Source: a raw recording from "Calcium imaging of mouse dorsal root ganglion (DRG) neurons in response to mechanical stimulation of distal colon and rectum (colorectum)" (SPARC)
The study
The authors image dorsal root ganglia (DRG) kept alive ex vivo and still connected to the mouse colorectum, to find which sensory neurons respond to mechanical and chemical stimuli there and where they lie.

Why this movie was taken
It is one of many routine recordings, not chosen for what it shows. L5 ganglion, female, 19.5 weeks, zymosan group. VGLUT2 neurons express GCaMP6f, brighter when calcium rises; few of a ganglion's neurons serve the colon. The file name suggests graded distension (15 to 60 mmHg); onset times are not recorded. Widefield; 175 frames, one kept in 12 of 2100, about 35 s (timed from this mouse's other recordings), so brief events can be missed. Scale unknown. Top: fluorescence as deposited, reduced in size. Bottom: same field, aligned, showing each spot's rise over its baseline relative to its surroundings (black none, white 4%), lightly smoothed; it hides field-wide changes, and focus shifts, movement or debris can light it up. Rings or crescents appearing when the tissue shifts are probably dust on the optics.

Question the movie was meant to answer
Do any neurons in this ganglion change their calcium signal during the recording, and if so, which and when?

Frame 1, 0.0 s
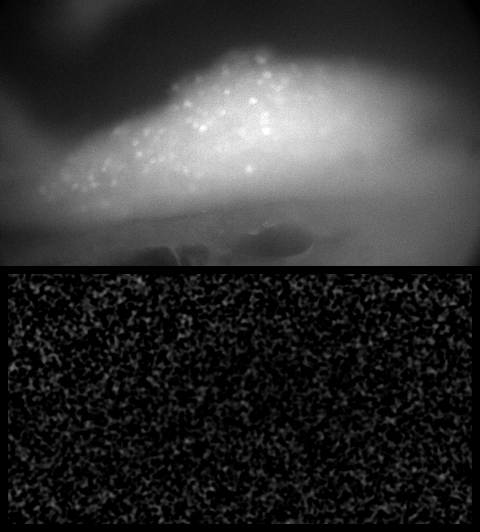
This L5 dorsal root ganglion holds the cell bodies of sensory neurons whose axons run out to peripheral tissue and in to the spinal cord. In the few that serve the colorectum, stretch of the gut wall is known to open mechanically gated channels at the endings. The resulting spikes travel toward the cord and can also invade the soma, where voltage-gated calcium channels open and GCaMP6f brightens, decaying over hundreds of milliseconds or more. Graded distension, if delivered here as the file name suggests, would ask which somata are driven and at what pressure. In other work zymosan inflames the colon and sensitizes its afferents, so responses could come at lower pressures, though one recording cannot show that.

At the start the ganglion appears at rest. Several dozen somata stand out as bright spots along its edge and left half, over a haze that probably comes from out-of-focus neurons and axons. Their brightness reflects reporter level, resting calcium and depth together, so the brightest cells are not necessarily active. The change map supports quiet: it holds only fine-grained noise, with no soma-sized rise over the ganglion. Neurons without visible somata may be silent, too deep or unlabelled.

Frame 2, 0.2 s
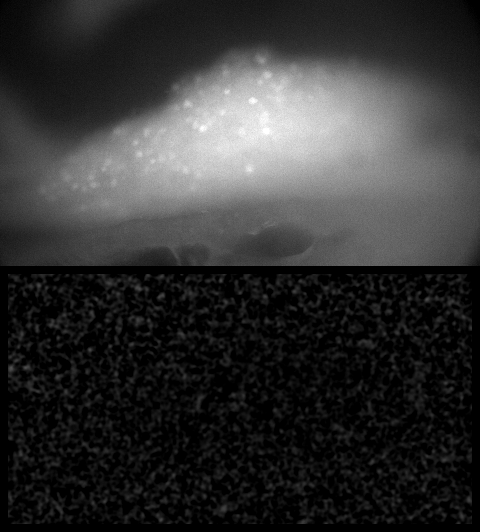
The ganglion stays at rest: no visible soma gains calcium over these 0.2 s. The same somata keep their places and relative brightness, and the change map still holds only fine-grained noise. A faint sliver beside one of the brightest somata is narrower than the cell and barely above that noise, so a tiny tissue shift explains it better than calcium entering the soma.

GCaMP6f rises within tens of milliseconds of a spike and fades more slowly, so a strong burst in a well-focused neuron should have left a glow here; one or two spikes, or firing in a deep cell, could still go unseen. Silence fits the known behaviour of sensory neurons, most of which fire little without input from their endings. Inflammation can raise spontaneous firing in some afferents, but none shows in this short stretch, which is too brief to argue against it.

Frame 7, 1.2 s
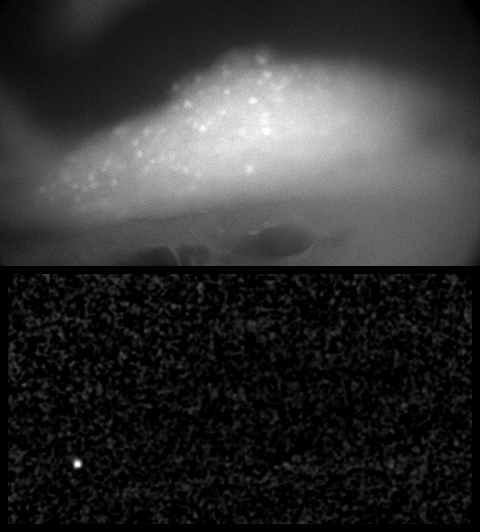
One neuron has become active: a small soma in the ganglion's tapered left end gains calcium while its neighbours stay at rest. The change map shows almost nothing there at 0.8 s, a clear soma-sized spot at 1.0 s and a brighter one at 1.2 s, near the top of the 4% scale. A cell barely distinguishable from the haze before brightens at the same place in the raw fluorescence, by about 9% at 1.2 s. The ganglion is practically still meanwhile, so calcium entry is the better reading.

GCaMP6f usually peaks soon after a single spike, so a signal still climbing 0.2 s later probably means several spikes reached this soma, each opening its calcium channels before the last load was cleared. In a repeat distension recording of this ganglion the tissue is displaced in steps, presumably as each rise in gut pressure pulls on the attached nerve. No displacement accompanies this onset, so spontaneous firing is more likely than early gut stretch, though a pressure too small to move the ganglion is not excluded. The cell's target is not shown.

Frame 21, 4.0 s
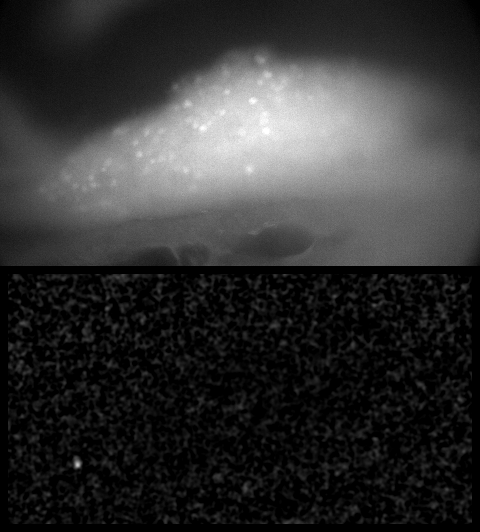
The active neuron is now clearing its calcium: its rise stays strong to about 3.4 s, then falls to less than half its peak by 4.0 s, still well above the noise. The map tops out at 4%, but the raw fluorescence of the soma peaks about 10% above rest near 1.6 s, dips at 2.2 to 2.4 s and recovers to about 9% by 2.8 s. A recovery partway through needs fresh calcium entry, so the neuron probably fired a train of varying rate that slowed or stopped around 3.4 s. In the same preparation GCaMP6f follows single spikes up to about 4 per second (PMC6513768), so an elevation this long is not one spike. Slow clearance could lengthen the fall: in DRG neurons generally, membrane pumps and the ER remove calcium, and mitochondria can take up a large load and release it slowly.

No other soma joins, so calcium entry remains confined to one visible neuron. The ganglion has not been displaced during the bout, so the end of a spontaneous burst explains the decline better than an afferent adapting to maintained stretch.

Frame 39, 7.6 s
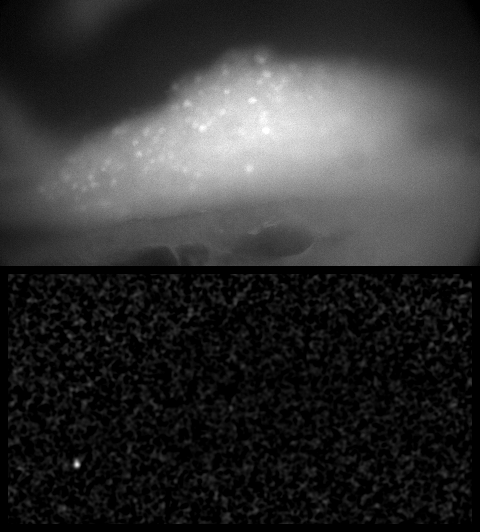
The same neuron has fired again, before it finished clearing its first calcium load. Its soma had fallen to about a fifth of its peak by 5.6 to 5.8 s, then jumped between 5.8 and 6.2 s to nearly the first bout's height. It weakens to about half by 7.2 s and recovers slightly by 7.6 s, so a few further spikes may have arrived, though that upturn is modest. The position is unchanged and no neighbouring soma brightens, which favours renewed calcium entry in one cell.

The first fall had a time constant of nearly 2 s, slow enough for tapering firing or gradual calcium removal. The restart needs new spikes either way, so the neuron is firing intermittently.

From about 5.5 s the whole ganglion is displaced, by less than a tenth of a soma's width, and stays so. A repeat distension recording of the same ganglion shows a similar displacement at the same time, so this is probably the first, weakest pressure step. The second bout starts about 0.4 s later, as stretch would do, but the neuron had already burst without any displacement, so chance timing remains possible.

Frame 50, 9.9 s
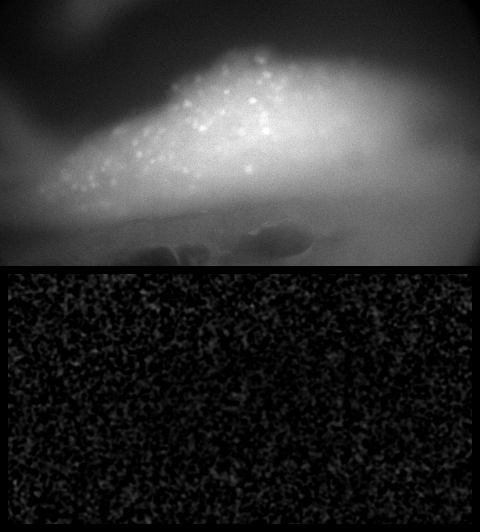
The neuron has ended its second bout of activity and is nearly clear of calcium. Its soma falls from a strong rise at 7.8 s to about half that by 8.4 s, holds near that level until 9.1 s, and is close to the noise by 9.7 to 9.9 s. The early fall suggests that strong firing stopped soon after 7.8 s. The plateau could mean that a few late spikes kept replacing calcium as pumps removed it, though the differences there are close to the noise and a slow tail of clearance could look the same.

This soma has now been elevated twice, for roughly 4 to 5 s each time, with starts about 5 s apart. Two bouts cannot establish a rhythm, but they fit bursting better than steady discharge. The ganglion's slight displacement holds to about 8.4 s and then relaxes gradually, so the calcium was already falling while the probable pressure step was still on. An afferent that adapts to held stretch would do this, as would a spontaneous burst running its course. No other soma responds.

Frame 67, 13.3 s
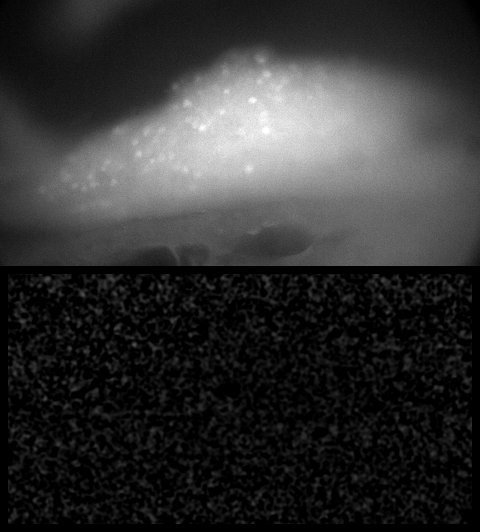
The neuron in the ganglion's tapered left end takes up calcium twice more, less and for a shorter time than before. One event starts between 10.3 and 10.5 s and fades by 11.7 s. The other starts at about 12.1 s, peaks at 12.3 s and is nearly gone by 13.3 s. Each raises the raw fluorescence by about 4 to 5%, half the earlier peaks or less, so the second is as real as the first.

Both fall with a time constant near 0.9 s, roughly half that after the long bouts. That fits one or a few spikes each, and suggests the earlier slow falls reflected tapering firing or a larger load rather than a fixed slow clearance in this cell.

The first of these events comes as the ganglion finishes relaxing from its earlier displacement. The second comes within about 0.2 s of a new displacement, which starts near 12.3 s, about 6.5 s after the last one, and is probably the second pressure step. Bouts have now come without displacement, soon after its onset, at its end and at its renewal, so gut stretch may contribute but does not explain them all. No other soma convincingly joins.

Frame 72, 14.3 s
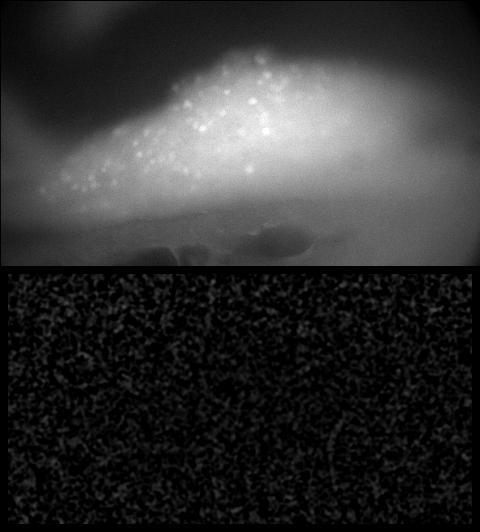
The ganglion's neurons are back at rest: between 13.3 and 14.3 s no soma gains calcium above the noise, and the neuron in the tapered left end loses what was left of its fourth event. This silence is shorter than some of its earlier pauses, so it could still restart.

The tissue, however, is being held displaced. The ganglion has crept toward its tapered end and upper margin since about 12.3 s, a little farther than the first time, and is still moving at 14.3 s. The thin arc in the change map at that moment, away from the visible somata, is probably dust revealed when the motion correction in the deposited frames jumps, rather than a responding axon.

A repeat distension recording of this ganglion shifts at the same time, while two shear recordings show no such step. This is therefore probably the second pressure step; bath flow or random drift would not be expected to keep time between recordings. Apart from the brief event at its start, no neuron has responded to it so far.

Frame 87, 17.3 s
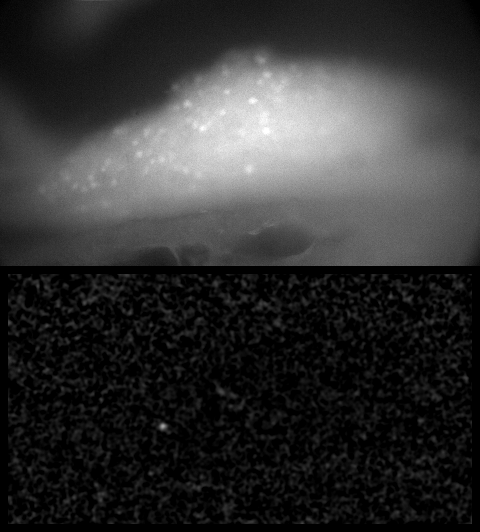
A second neuron has become active. Its soma lies in the left half of the ganglion, nearer the middle than the first neuron, and was already faintly visible at rest; it brightens by about 4% in the raw fluorescence too. The change map shows almost nothing there at 14.9 s, a clear soma-sized spot by 15.3 s and a strong one from 15.7 to 16.9 s, easing slightly by 17.3 s. Neighbouring somata stay unchanged, so calcium entry explains this better than movement. A rise over several tenths of a second, held for more than a second, suggests a short train of spikes.

The first neuron stays silent. The second neuron's rise comes almost 3 s after the ganglion began its second displacement, and its calcium does not drop when the ganglion springs back at about 16.9 s. An afferent encoding that stretch should start nearer its onset and weaken with release. A soma at the same place also fires in a mucosal-shear recording made at this depth, where the ganglion shows no such steps, and briefly at a different time in a repeat distension recording. Spontaneous firing, or a stimulus other than this distension, is therefore more likely, though delayed recruitment is not excluded.

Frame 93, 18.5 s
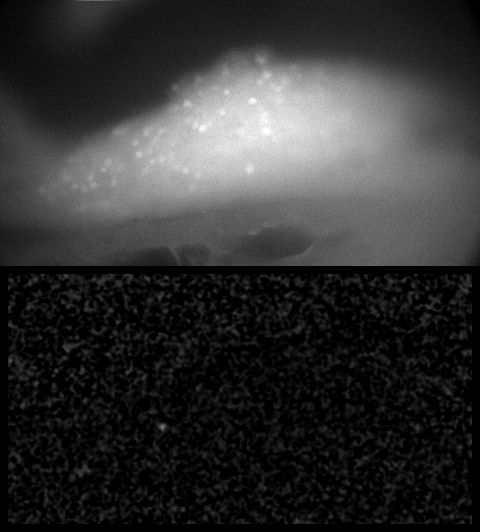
The second neuron is now losing calcium, though its soma remains clearly above the noise. Its rise holds nearly steady to about 18.1 s, then weakens to roughly half by 18.5 s. Calcium entry has therefore fallen below the rate at which pumps and stores remove it. The elevation has lasted over 3 s, which strengthens the case for a spike train rather than a single spike.

The fall begins more than a second after the ganglion sprang back from its displacement, so it does not follow the probable release of gut pressure. It looks more like a burst ending by itself. So far it is about as fast as the first neuron's drop after its second bout, so nothing yet suggests that the two cells clear calcium differently.

The elongated smear seen at 17.3 s has faded without becoming soma-sized, which supports not counting it. A faint diffuse patch at the ganglion's lower left edge at 18.5 s is too weak to show the first neuron, or any other, joining.

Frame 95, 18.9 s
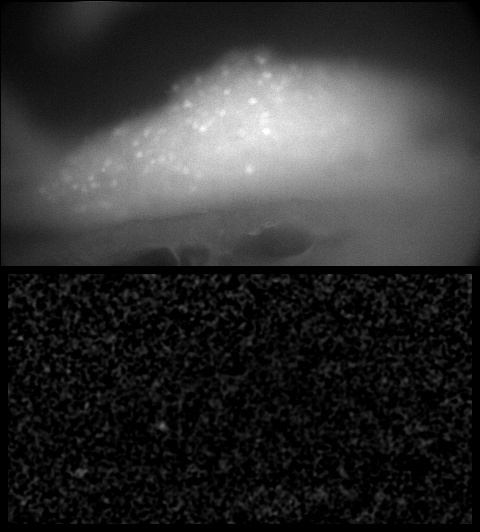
The ganglion is pulled abruptly between 18.5 and 18.7 s, in the same direction as before but farther and faster, and no neuron visibly answers. It comes about 6.5 s after the second displacement began, and a repeat distension recording of this ganglion moves at the same moment, so this is probably the third pressure step. Brightness over the ganglion falls about 2% with it, a fieldwide change the map hides and the opposite of widespread calcium entry.

The second neuron's calcium holds about the same modest rise from 18.5 to 18.9 s, still above the noise, with no renewed burst. A nearly level tail could mean that sparse late spikes are replacing some of the calcium being pumped out, or that the remaining load is leaving slowly.

The faint patch at the ganglion's lower left edge has stayed in place through 18.9 s, but it strengthens as the tissue moves, and it is broader and dimmer than the active soma. Displaced, out-of-focus cells explain it better than calcium entry, so it is not a third responder.

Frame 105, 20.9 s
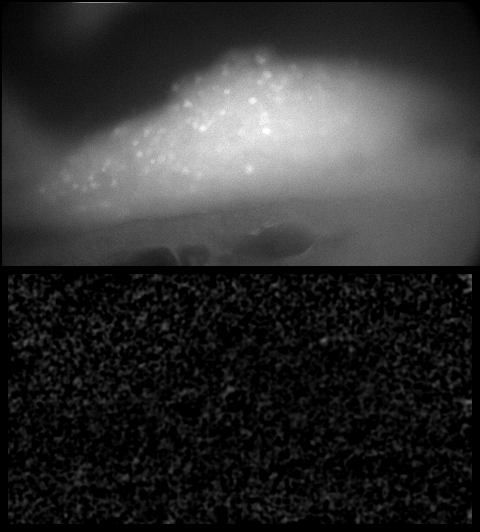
The ganglion is held in its third displacement while the second neuron clears most of its calcium. Its soma falls gradually, from a modest rise at 19.3 s to close to the noise by about 20.5 s, and a residue of about 1% may remain. The elevation has lasted about 5 s. From 18.1 s the fall fits a single time constant of about 2.4 s, a little longer than the first neuron's 1.6 to 1.8 s after its long bouts. It therefore needs no late spikes, though a few are not excluded.

The first neuron shows no clear new bout, and no other soma fills with calcium. If this is the third pressure step, neither earlier responder is driven by it. In the group's published work fewer than 1% of colorectal afferents lay in L5 (PMC6513768), so a ganglion without a visible responder is unsurprising.

The diffuse patch at the lower left edge fades, returns weakly at 20.3 to 20.5 s and is lost by 20.9 s, while a thin arc, probably dust exposed by the displacement, appears near the ganglion's middle from 19.9 s. Movement is the likely cause of both.

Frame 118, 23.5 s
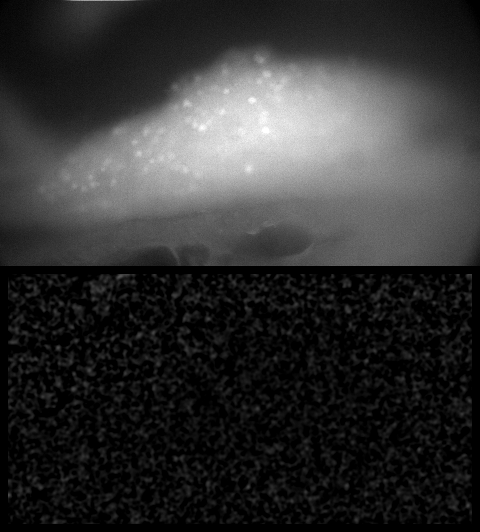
The ganglion stays displaced to 23.3 s and springs back by 23.5 s, yet no soma gains calcium during the hold or at the release. The displacement lasted nearly 5 s, matching the 5 s steps of the group's published distension protocol (PMC6513768), so this is probably the third pressure step ending. Brightness over the ganglion recovers at the same moment, as expected if the movement had lowered it.

The first neuron has now gone about 10 s without a clear event, far longer than the pauses between its bouts, so its drive appears to have stopped rather than paused. The second has been without clear firing for about 3 s after a single bout, too short to say whether it too fires intermittently.

An afferent that encodes pressure should fire more in a stronger step. Neither cell did, which weakens distension as the cause of their earlier firing, although adaptation or sparse single spikes could be missed. The thin arc near the ganglion's middle is gone after the release, which supports dust exposed by the displacement over a responding axon.

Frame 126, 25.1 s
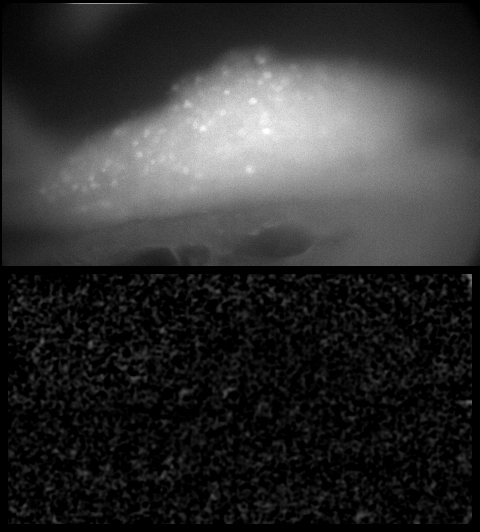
The ganglion is pulled abruptly again between 24.9 and 25.1 s, and no visible neuron has yet responded. Neither earlier responder restarts and no other soma gains calcium above the noise. The displacement is in the same direction as before and at least as large. It starts about 6.5 s after the previous one, after a rest of about 1.5 s, and the repeat distension recording moves at the same moment. This is therefore probably the fourth and strongest pressure step.

Brightness over the ganglion falls again with the shift, by about 2%. Empty strips at the field's edges show that the deposited frames were already shifted to correct motion, hiding most of the displacement. Faint crescents appearing then, narrower than somata, are probably dust rather than calcium.

The second neuron has been without clear firing for about 5 s, as long as its single bout, so it shows no sign yet of the repeated firing seen in the first. The first has had no clear event for about 12 s. A high-threshold afferent would be expected to respond now; only the first fifth of a second has been seen.

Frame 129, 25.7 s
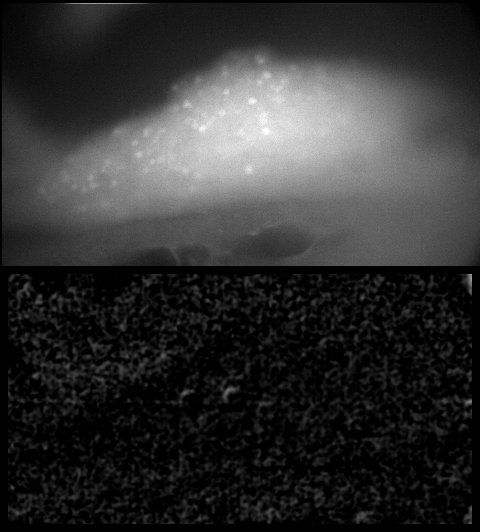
The ganglion is held in its new displacement, but no visible neuron answers: neither earlier responder restarts, and no other soma gains calcium above the noise by 25.7 s. The two crescents near the ganglion's middle strengthen together over these 0.6 s. They are narrower than somata and share the same curve, so dust exposed by the shift explains them better than calcium entry into two cells.

A faint, broad band also builds along the ganglion's upper left margin from 25.3 s. It follows the tissue edge and contains no distinct soma, so the margin is probably being displaced or tilted. Weak calcium entry in many out-of-focus cells or axons could look similar, but would not explain the crescents.

The tissue made one quick move and has stayed near its new position, as a sustained pull from a distended gut would hold it. In L6 ganglia of other mice in this dataset, single somata brighten within about a second of similar steps. None does so here.

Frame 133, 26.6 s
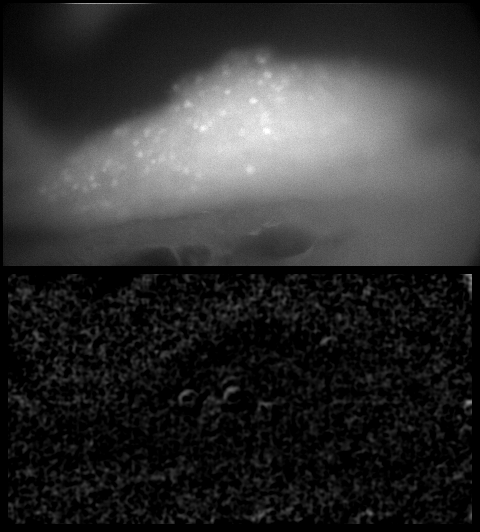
No neuron visibly responds while the ganglion stays displaced. From 25.7 to 26.6 s no soma gains calcium above the noise, and both earlier responders stay quiet, the first for about 13 s and the second for about 6 s. The two crescents persist without filling in as a calcium-loaded soma would, the one nearer the tapered end curls further round, and a third faint arc appears toward the ganglion's far side by 26.4 s. Similar outlines at separate places fit dust exposed by the shift better than several cells firing.

The broad band at the upper left margin spreads along the edge at 25.9 to 26.1 s, then becomes more diffuse. Much of it lies at or beyond the tissue border, where no somata are visible, which weakens the alternative of calcium entry into many out-of-focus cells.

The few L5 colorectal afferents found in the group's published work were all high-threshold muscular afferents, firing at 30 mmHg and above (PMC6513768). Such a cell in view should be active in a step this strong, so probably none is visible at this depth.

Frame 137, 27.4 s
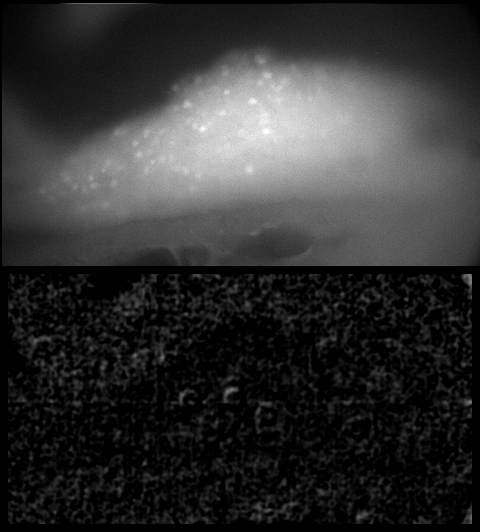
The ganglion is still held displaced and its neurons stay quiet: from 26.6 to 27.4 s no soma gains calcium above the noise, and neither earlier responder restarts. The hold has lasted more than 2 s, as a maintained gut distension would make it.

The two crescents stay hollow, and the one nearer the tapered end fades somewhat. From 27.2 s a faint, open outline appears just beside one of the brightest somata near the middle, but that soma does not light up, so this too is probably dust exposed by the shift. The weak patches growing at upper left lie mostly at or outside the ganglion's margin, further weakening the idea of calcium entry into out-of-focus neurons.

Low- and high-threshold muscular afferents both fire at strong distension in this preparation (PMC6513768). More than 2 s without a detectable response therefore suggests that any afferents being driven are unlabelled, too deep, or not in this ganglion.

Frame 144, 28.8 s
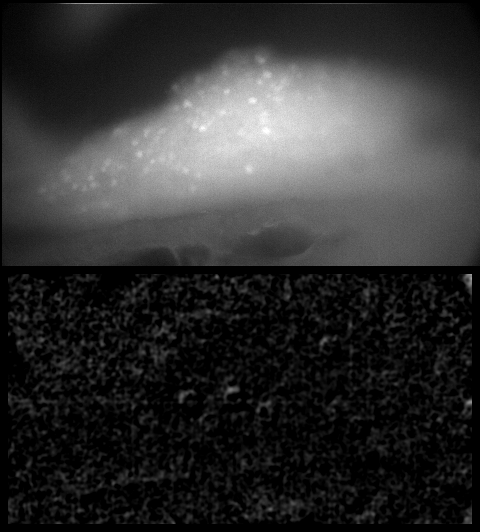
The ganglion's visible neurons stay at rest nearly 4 s into the held displacement: from 27.4 to 28.8 s no soma fills with calcium above the noise. The first responder has now been quiet for more than 15 s and the second for about 8 s, so neither has been recruited by what is probably the strongest pressure step.

The tissue sags slightly from its greatest displacement but does not reverse, as a stretched gut wall would if it yielded a little at constant pressure. The two crescents, open arcs bright on their left and upper sides at 27.4 s, become mainly upper arcs by 28.2 to 28.8 s, and a similar arc strengthens toward the ganglion's far side from 28.4 s. Calcium entering separate cells would not turn their outlines together; small changes in the frames' motion correction against fixed dust would. The patches along the upper left margin weaken over the same period, as expected if they came from the tissue edge.

Persistent silence this far into the step argues against slow recruitment as well as a response at its onset.

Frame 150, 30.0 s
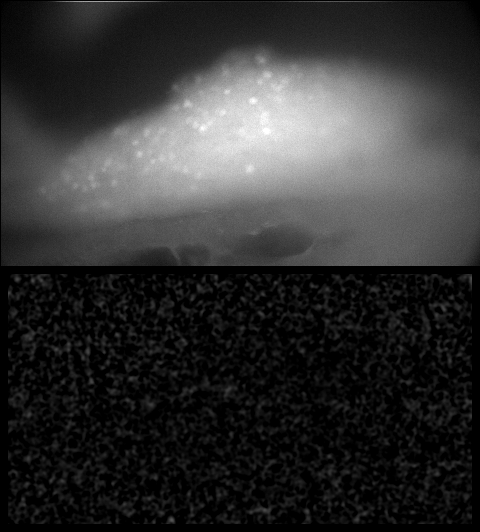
The ganglion springs most of the way back between 29.8 and 30.0 s without any visible neuron responding. From 28.8 to 30.0 s no soma gains calcium above the noise. The first responder has now been quiet for about 17 s and the second for nearly 10 s. The crescents persist to 29.6 s, weaken together at 29.8 s and are almost gone by 30.0 s, when the whole change map returns to even, fine noise. Outlines that vanish together fit dust falling back into register as the tissue returns, not several cells clearing calcium in step.

The displacement lasted about 5 s, began and ended abruptly, and reverses at the same moment in a repeat distension recording. A passing gut contraction or fluctuating bath flow would not be that regular, so this is probably the fourth pressure step being released. No detectable firing accompanied either the pull or its release, though sparse spikes or deep cells could be missed.

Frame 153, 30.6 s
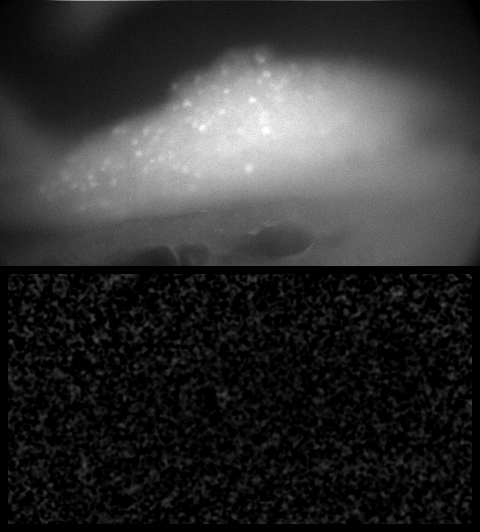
The ganglion is at rest again: from 30.0 to 30.6 s no soma gains calcium above the noise. The first responder has now been quiet for more than 17 s and the second for about 10 s, so neither has shown a delayed burst in the half second or so since the tissue sprang back.

The tissue finishes most of its return over this time, the last part more slowly than the first, as an elastic preparation unloads. The crescents do not come back and the change map stays evenly fine-grained. If the pressure has been released, an afferent excited by unloading might have fired about now. None is detected, though half a second is short and one or two spikes, or firing in a deep cell, could be missed.

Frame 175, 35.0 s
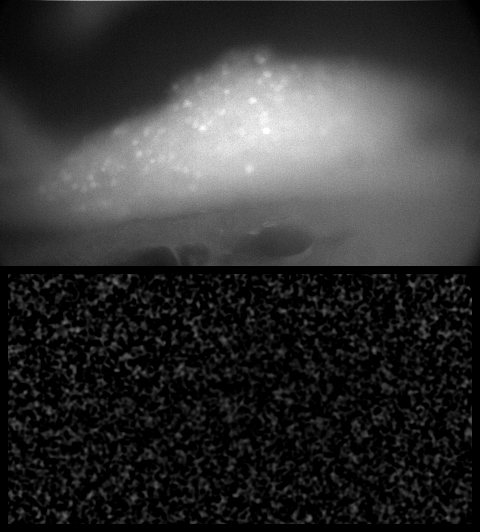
The ganglion ends the recording at rest: from 30.6 to 35.0 s no soma gains calcium above the noise. The first responder has had no clear event for about 22 s and the second for about 15 s, so neither shows a delayed discharge after the last displacement. Faint patches from 31.4 to 34.2 s lie outside the ganglion, where no somata are visible, and the stronger grain at 35.0 s covers the whole field, so neither suggests firing.

Two neurons therefore changed clearly: one in the tapered left end, in bouts starting near 1, 6, 10.4 and 12.2 s that grew weaker, and one nearer the middle, once, from about 15.3 to 20.5 s. The longer bouts were probably spike trains. The ganglion was displaced four times, from about 5.5, 12.3, 18.7 and 25.1 s, each probably a distension step. The first neuron burst before any of them and both were silent in the two strongest, which does not fit pressure coding. Spontaneous firing is more likely, with some influence of the weak steps on the first neuron possible. Without traced axons neither can be called a colorectal afferent, nor its firing an effect of zymosan.

